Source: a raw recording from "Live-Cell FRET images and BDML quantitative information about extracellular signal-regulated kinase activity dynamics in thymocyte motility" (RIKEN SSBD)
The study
The authors use two-photon imaging of mouse T-lineage cells carrying a nuclear FRET biosensor for ERK (Lck-EKAREV-NLS) to study ERK activity and cell motility in lymph node, intact thymic lobe and thymic slices.

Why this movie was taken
It is one of several overlay recordings of sorted thymocyte subsets with or without MEK inhibition; controls were filmed on different dates. Here CD4 single-positive thymocytes, pretreated with U0126 (10 µM, 15 min), were seeded onto a living unlabelled C57BL/6 thymic slice and imaged within 5 h. The region is medulla according to the paper, but cortex in the archive title. Green is CFP + FRET; magenta is red-channel autofluorescence; blue is probably collagen second harmonic (channel identities inferred). Labelled thymocytes are few, smooth green discs about 5-7 µm across, sometimes dim. White or magenta bodies (dendritic cells according to the paper) and green specks or granular clusters are inferred to be host autofluorescence. Colour and brightness do not report ERK activity. Maximum projection of 10 planes 3 µm apart, so cells can enter or leave in depth; 40 frames about 32.9 s apart, 0 to 21.4 min; field 145 µm wide. Background subtracted, lightly smoothed, fixed contrast; tissue and focus drift uncorrected.

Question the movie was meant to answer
How, if at all, do CD4 single-positive thymocytes move within the thymic slice after MEK inhibitor pretreatment?

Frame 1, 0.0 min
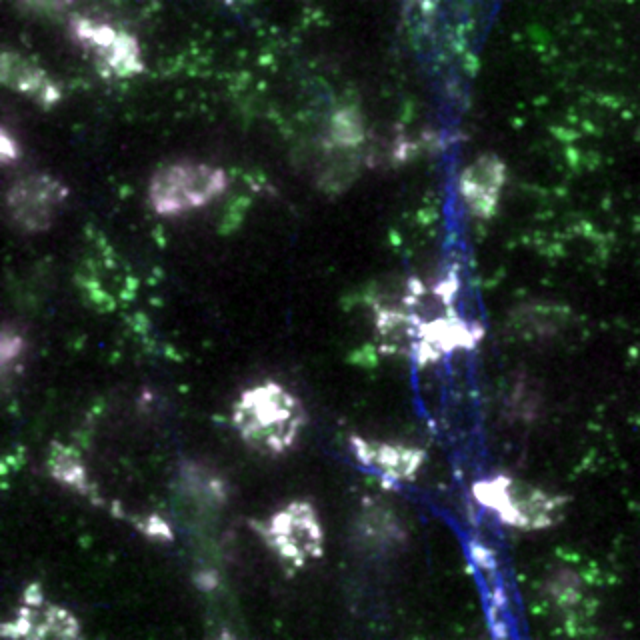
This is a living piece of thymus in which a few CD4 single-positive thymocytes, carrying a nuclear ERK biosensor, have been placed among unlabelled host cells. These thymocytes are nearly mature. In other work they crawl quickly through the medulla, guided by chemokines, and pause on antigen-presenting cells that test their T-cell receptors for self-reactivity. Receptor signalling activates ERK through MEK and can slow a cell, so pretreatment with U0126 asks how thymocytes move when that step is blocked. Residual inhibition during filming is assumed, because the overlay does not report ERK activity.

The host tissue forms a crowded landscape. Large, granule-packed autofluorescent bodies, some rounded with dark interiors and others drawn out into processes, are probably dendritic cells or macrophages loaded with lysosomal material. A forking bundle of fibres, probably collagen, runs past several of them and may mark a vessel or septum. The dark spaces are probably filled with unlabelled thymocytes and stroma.

Sensor-bearing thymocytes are scarce. The smooth patch beside the brightest host cell on the collagen, and a fainter one near the upper end of the bundle, are only candidates, since host granules share this signal. One frame cannot show motility; sustained displacement relative to the collagen and host cells will be the test.

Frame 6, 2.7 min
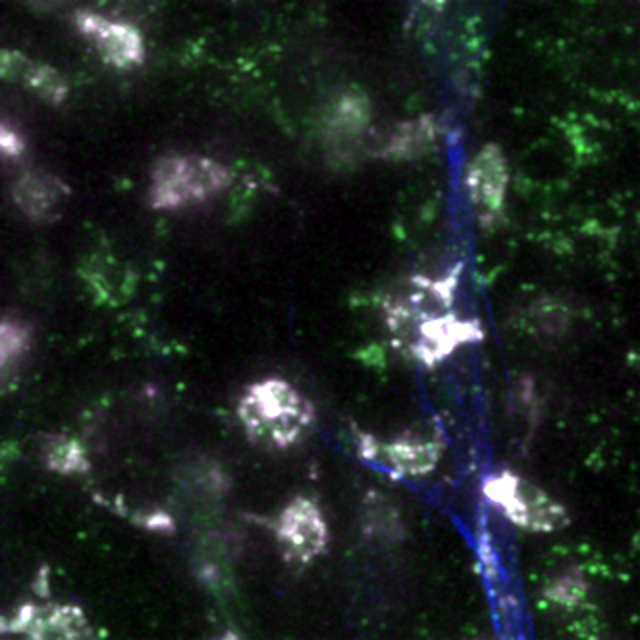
One U0126-pretreated CD4 thymocyte is already moving: the smooth, granule-free disc beside the upper end of the collagen bundle shifts by more than its own diameter in the first half minute, far beyond the shared tissue drift. It then turns back and slows, from about 12 to 3 µm/min, so a path of roughly 17 µm leaves it only about 6 µm from its start at 2.2 min. By 2.7 min it is gone, probably having crawled out of the imaged depth, although a focus shift could also have hidden it. U0126 pretreatment has therefore not abolished motility, but this cell searches locally rather than travelling, and one short track cannot give a typical speed.

The other candidate, beside the brightest host cell, keeps its irregular outline and moves only with the tissue, so it is either a stalled thymocyte or, more likely, host autofluorescence.

The host cells largely hold their places. The probable dendritic cell or macrophage in the collagen fork broadens toward the main bundle and raises a thin arm, becoming cup-shaped, probably as actin-driven protrusions probe its surroundings. Slight depth drift may add to this, since a nearby collagen strand fades.

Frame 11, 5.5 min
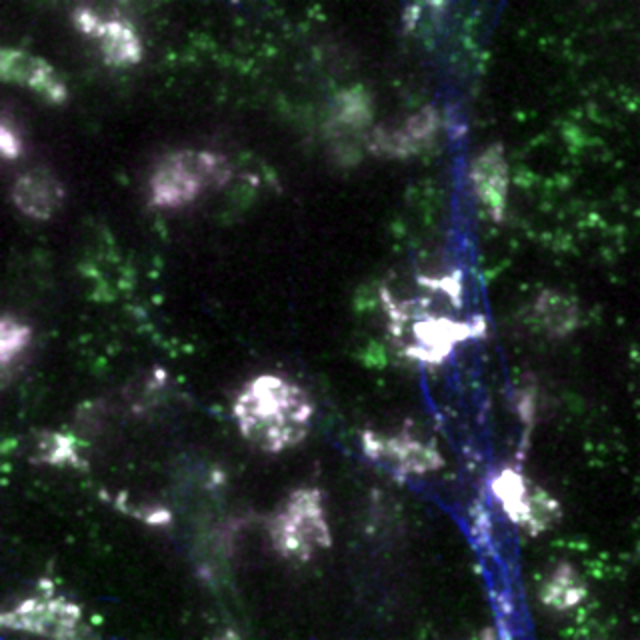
Two U0126-pretreated CD4 thymocytes are probably crawling at once, on opposite sides of the collagen. The first is a dim, smooth disc just below the brightest host cell. It creeps at about 4-6 µm/min from 3.3 to 4.4 min, then speeds up to about 17 µm/min as it leaves the collagen for the dark, cell-packed space beside the rounded granular cell, covering roughly 15 µm by 4.9 min. At 5.5 min only an indistinct smudge lies at that cell's flank, so it has probably changed depth.

The second appears at 4.4 min against a granular host cell across the collagen, slips off it and runs clear of it, covering about 19 µm by 5.5 min, or 17 µm/min, while its host neighbours stay put. Together they show that fast crawling, probably actin-driven, continues after MEK-inhibitor pretreatment, and that a cell can switch from slow to fast within a minute. The stationary candidate beside the bright host cell still does not crawl, favouring host autofluorescence.

The probable phagocyte in the collagen fork loses its cup shape, and the rounded cell below it becomes angular and briefly raises a thin spike. Both probably remodel protrusions while remaining anchored, though depth drift could contribute.

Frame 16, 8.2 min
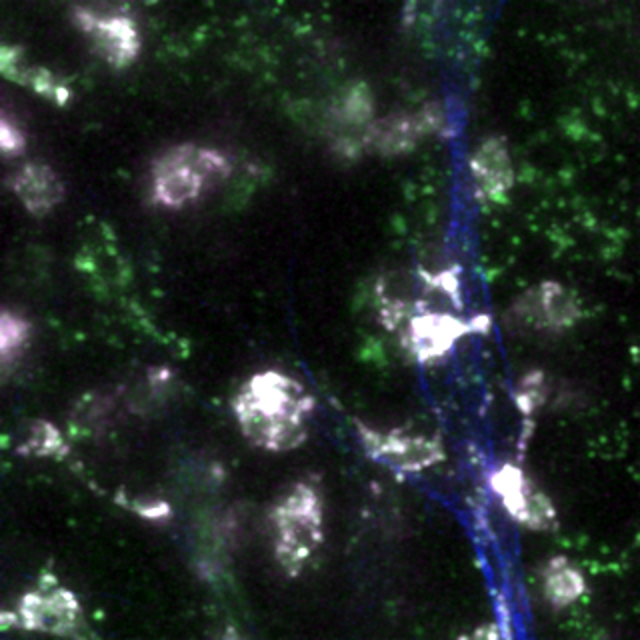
The U0126-pretreated CD4 thymocyte on the far side of the collagen keeps running, and its track shows sustained, directed crawling. Its smooth disc travels about 36 µm between 5.5 and 7.7 min, in steps of 12-22 µm/min, averaging about 17 µm/min. It draws out along its path at 6.6 min, as a nucleus does when actomyosin pulls it through a tight gap, passes the edge of the large host cell across the collagen at 7.1 min without stopping, and reaches the granules above the next round host cell at 7.7 min. At 8.2 min it is lost, probably in depth. From its first sighting at 4.4 min it has moved about 52 µm net along a 55 µm path, so it migrates persistently rather than wandering. MEK-inhibitor pretreatment prevents neither high speed nor persistence in this cell. The patch beside the brightest host cell still stays put.

The resident cells remain anchored while remodelling their edges. The probable phagocyte in the collagen fork flattens along its strand and keeps thin, changing spikes. The brightest cell's arm across the collagen thins by 6.6 min, then thickens into a knob by 8.2 min, probably through actin-driven retraction and re-extension. Depth drift may contribute, because a fine collagen strand and several dark cell interiors become clearer together.

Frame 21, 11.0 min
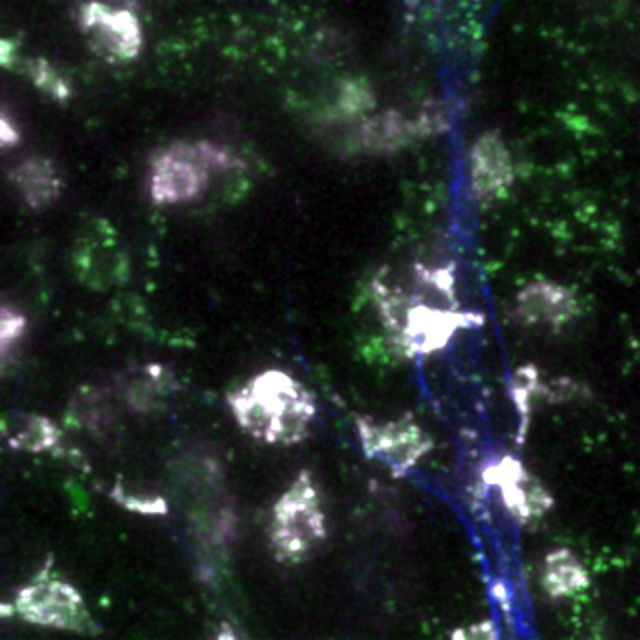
Another U0126-pretreated CD4 thymocyte crawls fast, this time on the near side of the collagen. A smooth, granule-free disc comes faintly into view below the thin, curved host cell at 9.9 min, probably rising into the imaged depth. It moves away from the collagen, then turns toward the neighbouring granular cell, brightening by 11.0 min. Its path of roughly 18 µm in 1.1 min, about 17 µm/min, far exceeds the slight movement of nearby host cells. Its oval outline suggests the nucleus deforming as actomyosin drives the cell through tight gaps. It matches the speed of the earlier runner across the collagen, so rapid migration after MEK-inhibitor pretreatment is not confined to one place, but two steps cannot show whether average speed or pausing has changed.

The anchored host cells keep reshaping: the cell below the collagen fork draws out a pointed tip, the fork cell becomes shorter and more compact, and the brightest cell's knobbed arm tapers. Protrusion remodelling is likely, with some contribution from depth drift.

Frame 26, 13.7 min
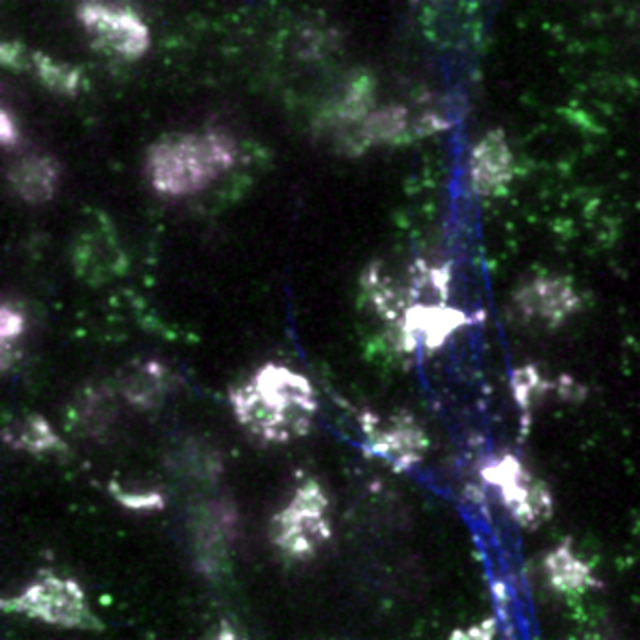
The U0126-pretreated CD4 thymocyte keeps crawling fast rather than settling on the granular host cell it was approaching. By 11.5 min its smooth disc has moved another 9 µm, about 17 µm/min, to just beneath that cell. It is missing at 12.1 min, and at 12.6 min a similar smooth disc lies on the cell's far side, about 17 µm from the last sighting. The probable reading is one thymocyte that squeezed past, since the implied speed, about 16 µm/min, is unchanged, though the gap leaves room for a second cell. No lasting arrest is seen at this possible antigen-presenting cell; whether they touched cannot be resolved. From 13.2 min another dim, smooth disc appears in the granule-rich tissue on the far side of the upper collagen and shifts about 4 µm by 13.7 min, possibly a further thymocyte.

The anchored host cells continue remodelling. The cell in the collagen fork draws in its angular far corner and rounds up, while the one below loses its continuous pointed tip, probably as actin-supported protrusions retract. Depth drift may contribute, because a fine collagen strand nearby sharpens over the same period.

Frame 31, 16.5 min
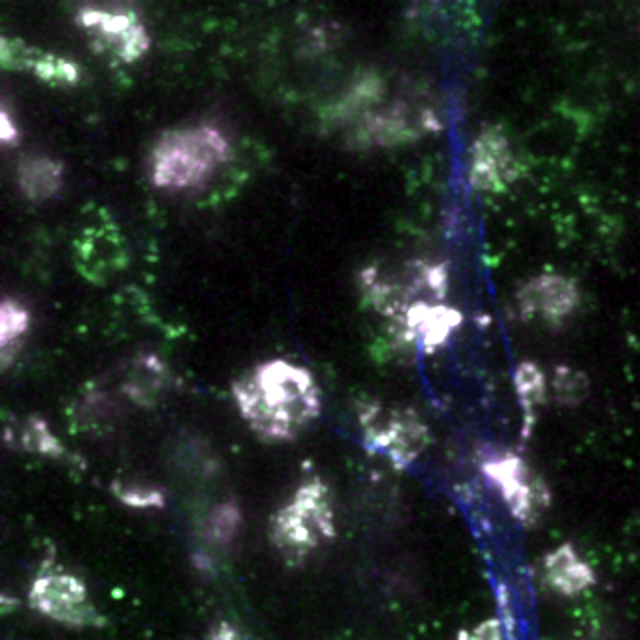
A U0126-pretreated CD4 thymocyte probably crawls in a stop-and-go fashion across the far side of the upper collagen, while another candidate settles. The dim, smooth disc there moves toward the collagen and the granular host cell beside it, covering about 26 µm between 13.7 and 15.9 min. Steps near 18 µm/min alternate with steps of 5-7 µm/min, averaging about 12 µm/min, before it fades at the host cell's edge by 16.5 min. Such alternation fits a cell squeezing through successive gaps or briefly scanning its surroundings.

At 15.4 min a second smooth disc appears between a chain of host granules and a granular host cell beneath it, and shifts only 3-4 µm by 16.5 min. It is probably a thymocyte that has slowed or is confined there. The fuzzy patch beside the brightest host cell remains in place, further favouring host autofluorescence.

The resident cells remodel without migrating. The brightest cell's bridge across the collagen fades until its terminal knob looks separate by about 15.4 min, while its body changes from a solid mass to rounded lobes. It probably thins this arm; actual severing cannot be resolved. Depth drift probably contributes, since one fork strand fades while a granule ring sharpens elsewhere.

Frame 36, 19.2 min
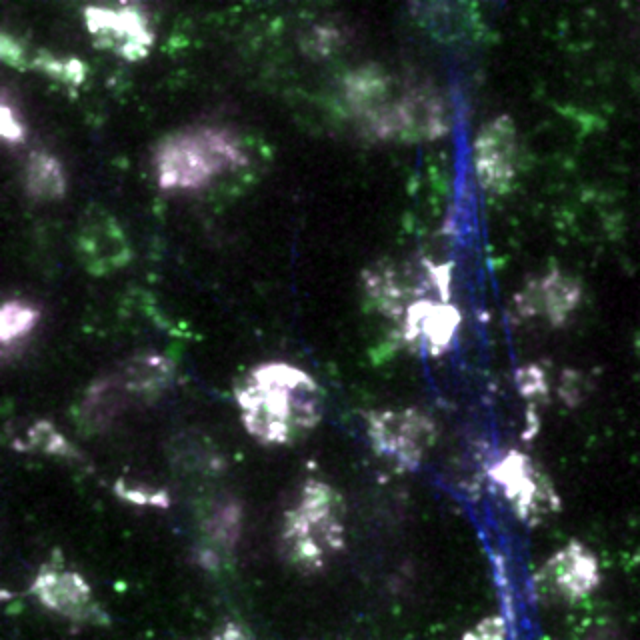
One candidate U0126-pretreated thymocyte lingers while another starts to crawl. The smooth disc between the granule chain and the granular host cell beneath it stays visible throughout, jostling at 1-3 µm/min and ending only about 1 µm from where it was at 16.5 min. It is probably paused or confined; contact with the host cell cannot be resolved. At 18.7 min another smooth disc appears against the upper collagen and moves about 9 µm along it toward the brightest host cell by 19.2 min, about 16 µm/min, probably using the narrow space beside the fibres as a path. Slow and fast cells therefore coexist in the same tissue at the same time. The fuzzy patch beside the brightest host cell is still stationary.

That brightest cell gathers its scattered upper granules into a flared stalk along the collagen, more continuous with the body by 19.2 min, perhaps packing lysosome-like material into a protrusion. A faint thread near its knob at 17.0 min favours a thinned arm over a severed one.

The large round granular cell fills its dark central gap by about 18.1 min, leaving a brighter core and a darker flank. Vesicle transport is possible, but the whole tissue shifts and brightens between 16.5 and 18.1 min, so a change of depth is at least as likely.

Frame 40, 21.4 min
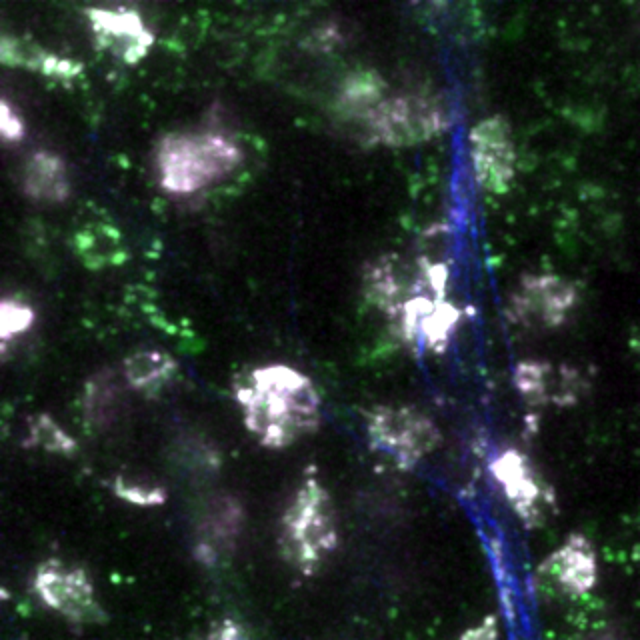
A U0126-pretreated thymocyte probably crawls along the collagen while another lingers nearby in the same tissue. The disc beside the upper collagen advances about 13.5 µm between 19.2 and 20.3 min, about 12 µm/min. At 20.3 min its smooth outline is stretched as it rounds the fibres just above the brightest host cell, as expected of a nucleus deformed in a tight passage; by 20.8 min only a faint trace remains, so it has probably left the imaged depth. The disc at the end of the granule chain shifts only 3-4 µm in 2.2 min, under 2 µm/min, and still looks paused or confined. A further smooth disc comes in at the field's edge beyond the collagen at 20.8-21.4 min. Fast and slow phases thus coexist after MEK inhibition; without matched controls, neither can be attributed to the inhibitor.

The brightest host cell's knob beyond the collagen moves roughly 3 µm back toward the body, mostly after 20.3 min, and a thin link is visible by 21.4 min. This argues against severing and fits actomyosin retraction. Across the collagen, another cell's curved tail shrinks to a spot, probably also retracting. The ring of granules sharpening in the host cell beneath the lingering disc may be only depth drift.

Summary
CD4 single-positive thymocytes search the thymus by actomyosin-driven crawling, squeezing between stroma, unlabelled thymocytes and antigen-presenting cells that can hold them through receptor contact. In this U0126-pretreated slice, few cells were labelled, but one or more could be followed for much of the film. A first cell wandered locally beside the upper collagen and vanished by 2.7 min. A second crept, then sped up, covering about 15 µm between 3.3 and 4.9 min. The longest run, on the far side of the collagen, covered about 55 µm, 52 µm of it net, between 4.4 and 7.7 min. Another cell travelled about 27 µm between 9.9 and 11.5 min and was probably seen again beyond a granular host cell at 12.6 min. A stop-and-go disc moved about 30 µm between 13.2 and 15.9 min, and one beside the collagen moved about 22 µm between 18.7 and 20.3 min. In contrast, one candidate lingered from 15.4 to 21.4 min, ending about 5 µm from its start. Gaps between sightings probably reflect cells leaving the imaged depth; some sightings may be the same cell.

The granule-packed host cells, probably dendritic cells or macrophages, kept their positions throughout but remodelled their edges. The fork cell lost its early cup shape, and the brightest cell thinned its arm over the collagen around 15 min, then drew the terminal knob back by 21.4 min. Depth drift probably contributed to some of these changes.

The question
Partly answered. After MEK-inhibitor pretreatment, CD4 thymocytes still crawl fast: two tracks average about 16-17 µm/min (4.4-7.7 and 9.9-11.5 min) and three others about 9-13 µm/min, while host cells hardly move. Movement ranges from nearly straight (4.4-7.7 min) to local wandering (0-2.2 min) and lingering at about 2 µm/min (15.4-21.4 min). U0126 therefore did not abolish motility, speed or persistence. One thymocyte in each of two untreated recordings from other dates averaged about 10 and 15 µm/min, with steps from under 1 to 26 µm/min, so the ranges overlap; with so few cells and different days, this cannot exclude a change in mean speed, turning or pausing. Identities are uncertain, projection hides movement in depth, and the overlay does not report whether ERK stayed inhibited during filming.

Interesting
1. Two fast thymocytes passed close to granular host cells without a lasting stop (7.1 min; probably 11.5-12.6 min), whereas one candidate lingered about six minutes beside another (15.4-21.4 min). This could separate brief scanning from a held contact, or simply open from confined space. Confidence is moderate for the movements, low for contact. Test with labelled dendritic cells, three-dimensional tracking, calcium imaging and MHC class II blockade, with and without U0126.

2. The brightest host cell's arm thinned to a knob joined by a faint thread, then shortened (about 15-21.4 min). This could be a collagen-gripping protrusion under contractile tension. Confidence is moderate for thinning and shortening, low for mechanism. Test with a membrane reporter, finer depth sampling and myosin or integrin inhibition.

3. The large round host cell's granules filled its central gap by about 18.1 min, perhaps through microtubule-based transport of lysosomes or digested cell remains. Confidence is very low, because the tissue shifted and brightened over the same minutes, so rotation or a change of depth could mimic it. Test with lysosome and nuclear dyes, apoptotic-cell labels and nocodazole.

